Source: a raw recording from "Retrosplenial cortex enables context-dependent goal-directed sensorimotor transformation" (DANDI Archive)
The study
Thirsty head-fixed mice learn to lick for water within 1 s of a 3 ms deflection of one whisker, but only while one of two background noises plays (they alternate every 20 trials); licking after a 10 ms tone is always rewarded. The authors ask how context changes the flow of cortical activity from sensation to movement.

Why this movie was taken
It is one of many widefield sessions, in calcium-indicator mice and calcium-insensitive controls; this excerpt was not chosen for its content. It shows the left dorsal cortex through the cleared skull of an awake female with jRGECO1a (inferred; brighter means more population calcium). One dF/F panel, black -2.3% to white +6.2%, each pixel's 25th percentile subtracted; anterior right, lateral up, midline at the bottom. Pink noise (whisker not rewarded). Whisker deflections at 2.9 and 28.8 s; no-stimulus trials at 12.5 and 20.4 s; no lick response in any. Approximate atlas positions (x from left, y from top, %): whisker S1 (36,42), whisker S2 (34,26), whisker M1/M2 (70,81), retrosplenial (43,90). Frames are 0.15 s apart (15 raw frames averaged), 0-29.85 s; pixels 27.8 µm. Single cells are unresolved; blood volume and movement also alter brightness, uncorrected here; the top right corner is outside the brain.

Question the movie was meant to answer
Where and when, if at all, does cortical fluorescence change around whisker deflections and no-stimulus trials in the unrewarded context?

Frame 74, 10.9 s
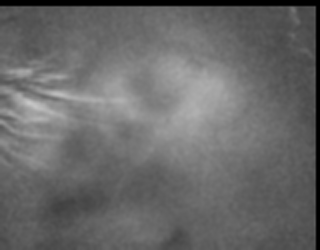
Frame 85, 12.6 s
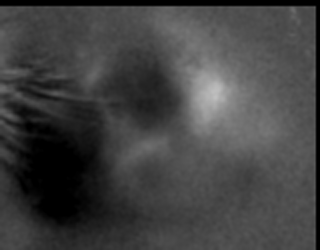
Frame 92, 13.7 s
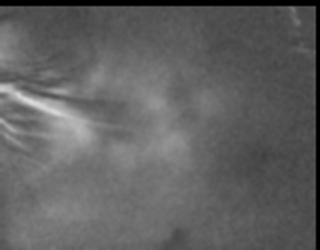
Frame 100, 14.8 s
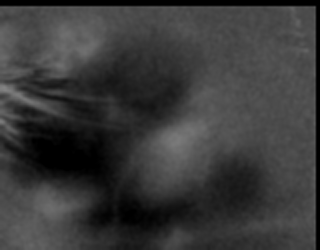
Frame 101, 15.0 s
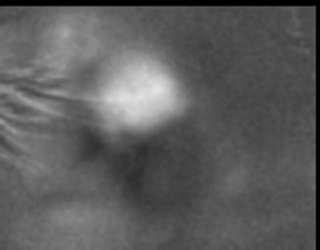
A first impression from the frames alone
A discrete motor-cortex node copies the sign of lateral S1, including its silences. The notes repeatedly say whisker M1/M2 stays near baseline. A small, separate patch lateral to that point recurs at nearly the same place. It is raised while the population anterior to whisker S1 is active (22.1 and 26.4 s, faintly at 15.0 s) and low while that population, or S1 more widely, is low (8.4, 12.6, 14.8, 20.4, 22.8, 25.6, 27.2 and 27.6 s). Mirror-like S1-M1 maps are established in mouse cortex. The inference here is that quiet phases, not only bursts, are shared across the gap with little signal between. The active S1 site lies anterior and lateral to whisker S1, so its frontal partner should also sit off the whisker M1/M2 point. A readout at that atlas point alone would miss this recruitment, so 'no frontal response' may be partly a choice of location.

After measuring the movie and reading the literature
Motor spot follows front whisker-cortex ups and downs
In this movie a frontal patch about 1 mm across brightens and dims, relative to its surroundings, together with the front part of the mouse's whisker/face touch area, where the known mirror-image map linking touch and motor cortex would place it.

Missing tests first: blood correction, movement regression, whole-session data and 100 Hz lag are not available here. One test went against the wider claim: when dips are defined on raw S1 brightness, the frontal patch dips significantly in only 2 of 5 calcium movies (66 of 115 events).

The first reader saw a small frontal patch, lateral to the whisker motor point, following the sign of activity in front of whisker S1. In this movie that holds. In local contrast the patch rises at 22 of 27 S1 peaks and falls at 21 of 23 troughs, while the whisker motor point does neither. The seed map has a separate peak at 74,66% (r=0.64, null maximum 0.32), and the link survives dropping the reader's frames (0.55). Ten of the 11 listed frames have the stated sign.

Some wording fails. The match rides on a broader shared signal and is weak in raw brightness. The tissue between varies more than the patch, but independently. Whisker S1 has a different partner, near the whisker motor point. 'Silence' only means low relative to a percentile baseline.

Elsewhere, a paired frontal peak appears in 4 of 4 other calcium movies, with local peaks and troughs of the right sign in 77 of 99 and 79 of 105 events. PB176 is weak. The single tdTomato control is not clean: correlations exceed their nulls (0.35 above 1 Hz, as in PB176), but its maps trace vessels, and its event changes are at most 0.036%. Blood probably contributes.

Topography decides the explanation. Sliding the seed forward through S1 moves the partner laterally, and sliding it laterally moves the partner forward, in 5 of 5 calcium movies against shifted nulls (p at most 0.022). The control fails the lateral sweep, and its forward trend is within chance (p 0.18). This matches the mirror-reflected map that the same laboratory published with axon tracing and light stimulation in jRGECO1a mice (PMC11469677); spontaneous barrel-motor maps are also established. What is left as new is only its appearance in ongoing local dips in this dataset. The cause, direct axons, thalamus or face movement, is untested. Averaging, baseline subtraction and clipping cannot make a focal partner that moves with the seed.

The practical remark partly holds: the node lies 1.07 mm from the approximate whisker motor point but 0.45 mm from the ALM point, so a whisker-motor readout would under-report it and the paper's ALM circle may catch it. The paper computes baseline seed maps from seven fixed seeds, with no anterior-S1 seed or sign split in the text read.

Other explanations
Blood volume/vessel, about 5% as main cause, a contribution likely. For: no correction; control spot-S1 partial r 0.64 and above-1-Hz r 0.35 exceed their nulls. Against: control maps follow vessels, its local event changes are at most 0.036% against 0.06-0.27% in calcium movies, and lateral sweep fails there. Only one control animal; no same-animal correction possible.
Movement/brightness artefact, about 3%: corner-flicker proxy r about 0 and ordered topography argue against; real movement untested.
Spatial-filter or peak-search artefact, about 2%: island also appears with global regression and no spatial filter; shift nulls passed. Part of the sensitivity is filter-dependent: raw-event results are weaker.
Face/whisker movement or common thalamic drive through the same map: cannot be separated here and is compatible with the main explanation.
Dedicated joint silencing, about 3%: low-half coupling is not consistently stronger (0.51/0.54/0.20/0.26/0.20 vs high 0.46/0.23/0.12/0.49/0.63) and raw-defined troughs reach significance in only 2 of 5 calcium movies.

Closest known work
Nearest, opened: PMC11469677: same laboratory, awake mice, jRGECO1a widefield; more lateral stimulation in barrel/S2 cortex gives a more anterior motor hotspot (slopes 0.46-0.66 in the significant lines), matching axons. Same: mirror-reflected S1-to-motor topography, focal frontal hotspot. Differs: evoked by light, not ongoing activity; no dips; posterior barrel cortex and S2 sites. Left as new: only that ongoing fluctuations, including local dips, follow the map in this dataset. It cites Ferezou 2007, Mao 2011 and Matyas 2010 for whisker somatotopy.
PMC5328594 (opened): spontaneous seed-pixel and spike-triggered widefield maps, awake and anaesthetised; barrel spikes link to barrel plus motor cortex and match seed maps attributed to axonal projections. Differs: no split by sign and no anterior-face node in the passages read.
PMC5798595 (opened): whisker movement maps and a general statement of mirrored somatotopy; no coupling of ongoing activity.
PMC10592480 (not opened, abstract only): cortex-wide spontaneous dynamics and dynamic connectivity in awake mice.

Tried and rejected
Raw seed maps alone: dominated by global signal in licking movies. Raw amplitude as proof of specificity: wM1/M2 also correlates (0.48), and raw events are largely global. Tongue-jaw S1 as partner in main: partial r -0.31, though +0.40 in PB175, so there the spot is also shared with tongue-jaw S1. Whisker S1 as partner in main: 0.13, at the null. Stronger coupling in lows: inconsistent. Spot minus ring against raw S1 changes: 0.70 and 0.66 in main and PB175 but only 0.17-0.21 in the other three. My earlier statement that the control shows no order at all was too strong and is withdrawn (forward sweep rho -0.84, p 0.18). Reverse seed from the spot peaks in lateral/anterior S1 but not exactly on the seed (142,54 in main).
Raw-data handling: 15-frame averaging hides lags under 0.15 s and cannot create a focal, moving partner; per-pixel 25th-percentile subtraction adds a constant and cannot change correlations, but makes 'low' relative; display clipping affects 6 of 200 frames at antS1; no duplicated frames. A 30 s excerpt per session limits event numbers. No projection was used.

